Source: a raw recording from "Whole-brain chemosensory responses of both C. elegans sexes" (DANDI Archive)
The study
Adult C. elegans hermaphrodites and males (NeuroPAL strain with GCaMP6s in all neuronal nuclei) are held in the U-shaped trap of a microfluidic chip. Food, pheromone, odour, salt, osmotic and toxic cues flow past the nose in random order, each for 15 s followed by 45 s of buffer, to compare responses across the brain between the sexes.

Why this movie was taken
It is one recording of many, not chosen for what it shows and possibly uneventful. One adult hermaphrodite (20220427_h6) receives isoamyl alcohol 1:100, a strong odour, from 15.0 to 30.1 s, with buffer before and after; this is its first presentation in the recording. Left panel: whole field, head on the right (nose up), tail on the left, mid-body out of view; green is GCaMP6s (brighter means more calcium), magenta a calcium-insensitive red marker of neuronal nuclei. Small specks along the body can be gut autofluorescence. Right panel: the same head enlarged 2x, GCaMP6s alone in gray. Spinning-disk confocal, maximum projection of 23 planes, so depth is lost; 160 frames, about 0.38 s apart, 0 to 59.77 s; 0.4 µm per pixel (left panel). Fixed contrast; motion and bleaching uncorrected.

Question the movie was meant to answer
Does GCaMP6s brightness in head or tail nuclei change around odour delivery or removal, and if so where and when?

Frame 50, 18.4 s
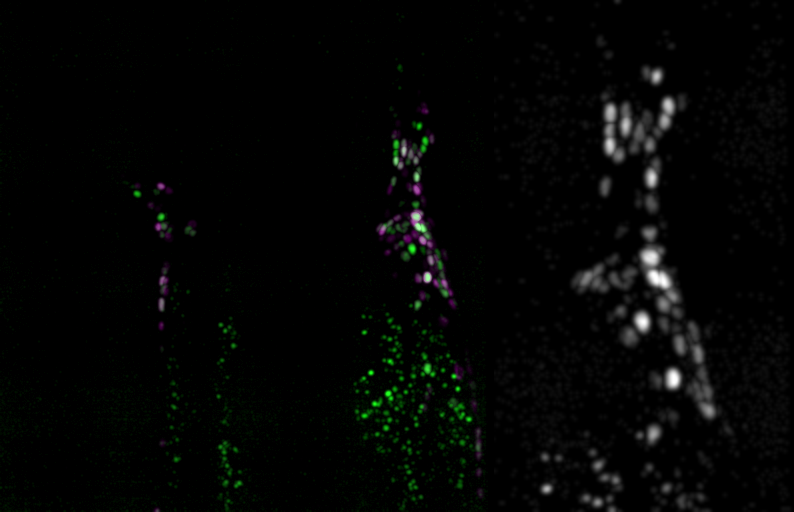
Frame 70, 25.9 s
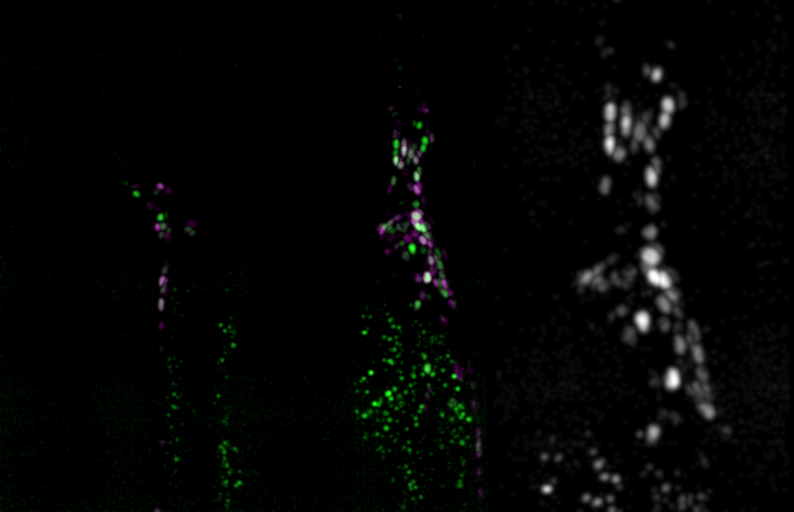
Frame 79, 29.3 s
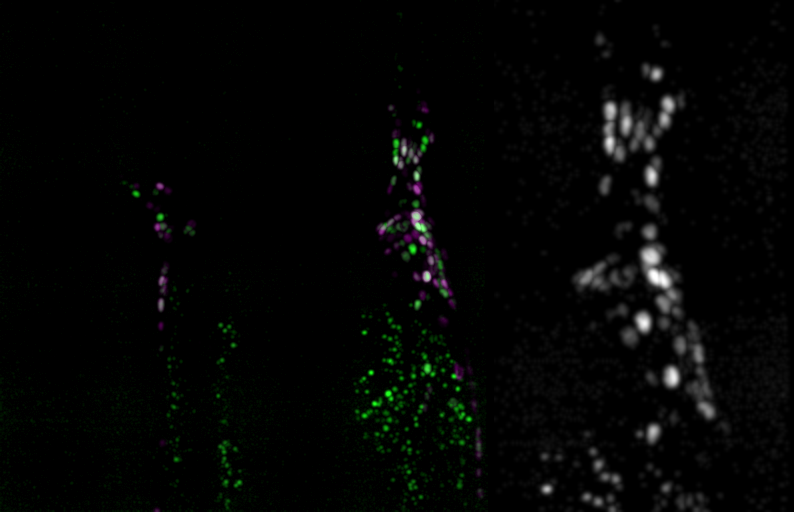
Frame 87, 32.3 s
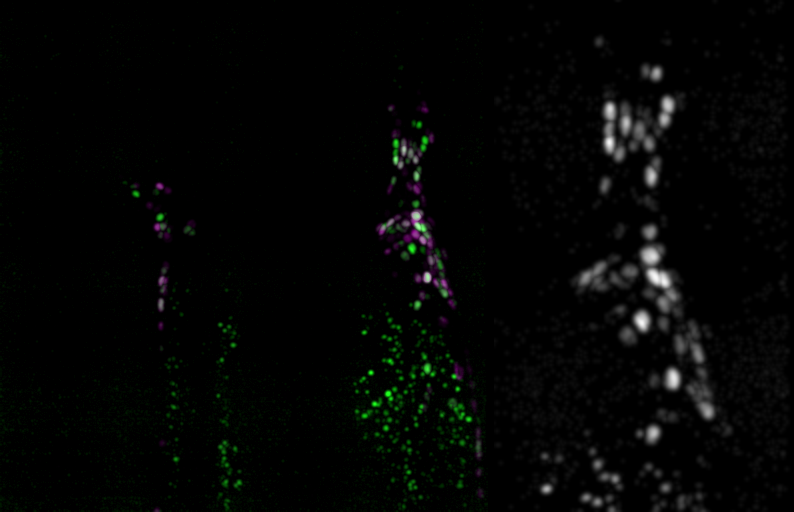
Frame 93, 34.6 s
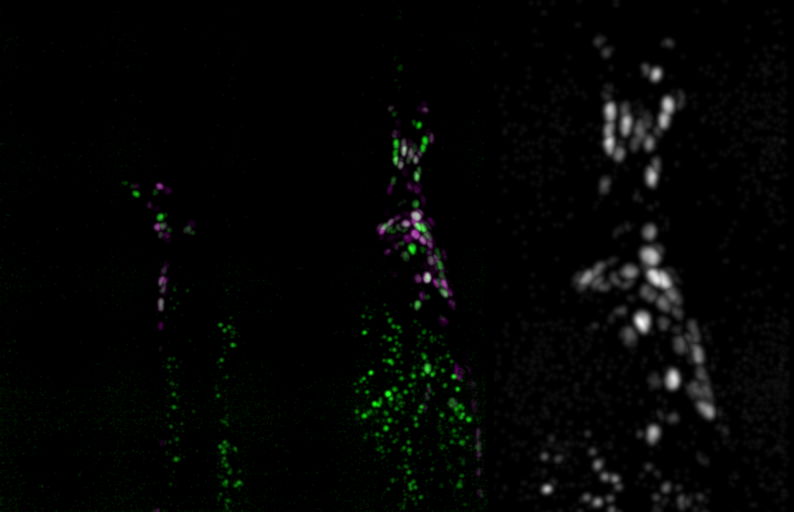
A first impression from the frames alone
The on-response ends faster than it builds, and far faster than the off-responses decay. Seen (notes): the on-responding nucleus takes from about 16.5 to 21 s to reach its plateau, yet falls from about 31 s to roughly a quarter of it by 32.3 s. The off-responding nuclei take many seconds to lose half their rise (to about 39 and 42 s). Established: GCaMP6s decays slowly, and nuclear signal is further delayed, so a fall faster than the rise is unexpected. Inference: the odour neuron may be actively shut off on removal, by hyperpolarization or synaptic inhibition. Since similar indicator in the same worm can fall this fast, the slow off-decays probably reflect lasting activity or calcium, not only indicator kinetics. The low end of the display contrast could exaggerate the fall.

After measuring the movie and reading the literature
Odour cell's quick shut-off is a floor artefact
One odour-activated nerve cell only seems to switch off faster than it switches on because the faint channel shown as calcium signal loses dim light; a brighter channel of the same movie shows it fading more slowly than it rose, though still about four times faster than the two cells that respond when the odour leaves.

Two tests the claim would need could not be run: a second isoamyl alcohol presentation, and a dye profile of the odour at the nose. Everything below rests on one ON nucleus, two OFF nuclei and one worm.

When isoamyl alcohol reaches the nose one nucleus brightens, and when it leaves two others brighten instead. The events are real. In green the ON nucleus rises from 16.7 to 18.9 s and keeps 27% of its plateau at 32.0-32.7 s; the OFF nuclei reach half decay at about 39 and 43 s. But the green fall is not established as faster than the rise: ratio 0.77, range 0.45-1.19.

Green is a poor witness for this nucleus. Its pixels are mostly at zero before the odour and again after about 34 s, so a tail would be invisible. The magenta channel, captioned calcium-insensitive, follows all three responses with about ten times the amplitude, while a bright neighbour stays steady in both channels. This holds beyond one worm: all six movies have strongly changing magenta nuclei (58 of 280), and magenta has the better signal-to-noise in 273 of 280. Swapped or mislabelled channels is my inference, untested.

In magenta the asymmetry reverses: rise tau 1.16 s, fall 2.21 s, ratio 1.87 (1.53-2.28), with 51% left at 32.3 s. A soft floor linking magenta to green, fitted only before odour end, predicts a green fall of 1.00 s against 1.04 s observed, and 27% remaining in both; it halves the error of a straight line.

Several measurements limit this. Only 45 of 280 nuclei are floor-limited. The floor does not improve the fit for either OFF nucleus, nor usefully for a food-responding nucleus in rec_16066945, where green falls faster than magenta for another, unknown reason. Elsewhere three of six regions favoured the floor, two of them probably one nucleus. Relative changes are larger in green in 176 of 280 nuclei, partly noise.

Maximum projection hides depth shifts and overlap, and smoothing and contrast limits could add to the floor; I cannot tell whether it lies in the deposited volumes or the rendering. The excerpt is one presentation.

What survives is modest: ON decays about four times faster than OFF (2.2 v about 9 s), so indicator kinetics alone do not set the OFF decay if both cells carry similar indicator. The nearest opened paper, PMC8600271, already reports AWA and ASH as ON, AWC and AWB as rebound neurons for strong isoamyl alcohol. I could not name these nuclei or find the source paper. Active shut-off is neither needed nor tested. For dim nuclei, kinetics should be read from magenta, and the channel order checked.

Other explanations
1. Active shut-off by hyperpolarisation or inhibition, about 4%. Needs mutants or voltage recording, not possible here. For: the fall is prompt. Against: in magenta the fall is slower than the rise and returns to baseline (1.5-1.7) without clear undershoot; a small undershoot could be hidden by nuclear GCaMP.
2. Slow arrival with abrupt washout, about 4%. Needs a dye profile, not available. Against: lags at the two valve edges are similar (ON rise 16.2-16.4 s, ON fall 31.0 s, OFF rise 31.1-31.4 s) and OFF rise taus (0.85-1.2 s) resemble the ON rise (1.2 s); different cells, so only indirect.
3. Motion, focus or haze, about 2%. Against: steady neighbour; magenta 9-12 px from the ON centre changes only 0.31 to 0.42. Depth shifts of one nucleus cannot be measured in a projection.
4. GCaMP bleed-through into a true red marker: unlikely. It would need gain about 10, yet a nucleus with green 7 has magenta 3, and rec_16066979 (207,81) goes 3.2 to 7.8 in magenta with green flat.
5. Photoconverted red GCaMP (PMC4575167): calcium-sensitive red is possible; channel gains unknown, so not excluded. It would still make magenta a calcium trace.
6. GCaMP saturation at the plateau, shortening the rise and delaying the fall in magenta: not excluded (about 2%).

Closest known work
All opened as passages around search words, except PMC4575167 (first 12,000 characters).
Nearest: PMC8600271. Same: strong isoamyl alcohol drives AWA and ASH (inward current at 1%) and suppresses AWC and AWB, which rebound on removal. Differs: patch clamp and single-neuron imaging; no ON-fall v OFF-decay comparison in the passages read. 
PMC4577979: AWA on at benzaldehyde addition, AWC, AWB and ASE at removal; time to peak differs by neuron. Different odour.
PMC6894930: AWA, AWC and ASK responses to isoamyl alcohol pulses of 10 s at micromolar doses.
PMC11593760: ASH responds to high isoamyl alcohol; AWA decay half-times measured during odour, not after.
PMC10542313: decay differs among GCaMP variants and localisations in worms.
PMC4575167: photoconverted red GCaMP stays calcium-sensitive.
Left as new: only the technical point about these movies' channels.

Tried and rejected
Fits of the full green ON fall from about 28 s (tau 3.4 s, start 28.4 s) mix a dip before odour end with the fall; later fits start at 29.3 s. My first report said green was 'often' floored; counting gave 45 of 280, so it is withdrawn. Some floor fits in other movies were degenerate. Apparent changes at (173,144) and (71,150) look partly like drift edges. Cell identities not assigned: AWA or ASH for ON, AWB, AWC or ASE for OFF, are guesses from literature. Nuclei changing by over 100% in green but under 30% in magenta: 0 here; 1 flagged in rec_16066979 at 30%, near (207,312), low and noisy.

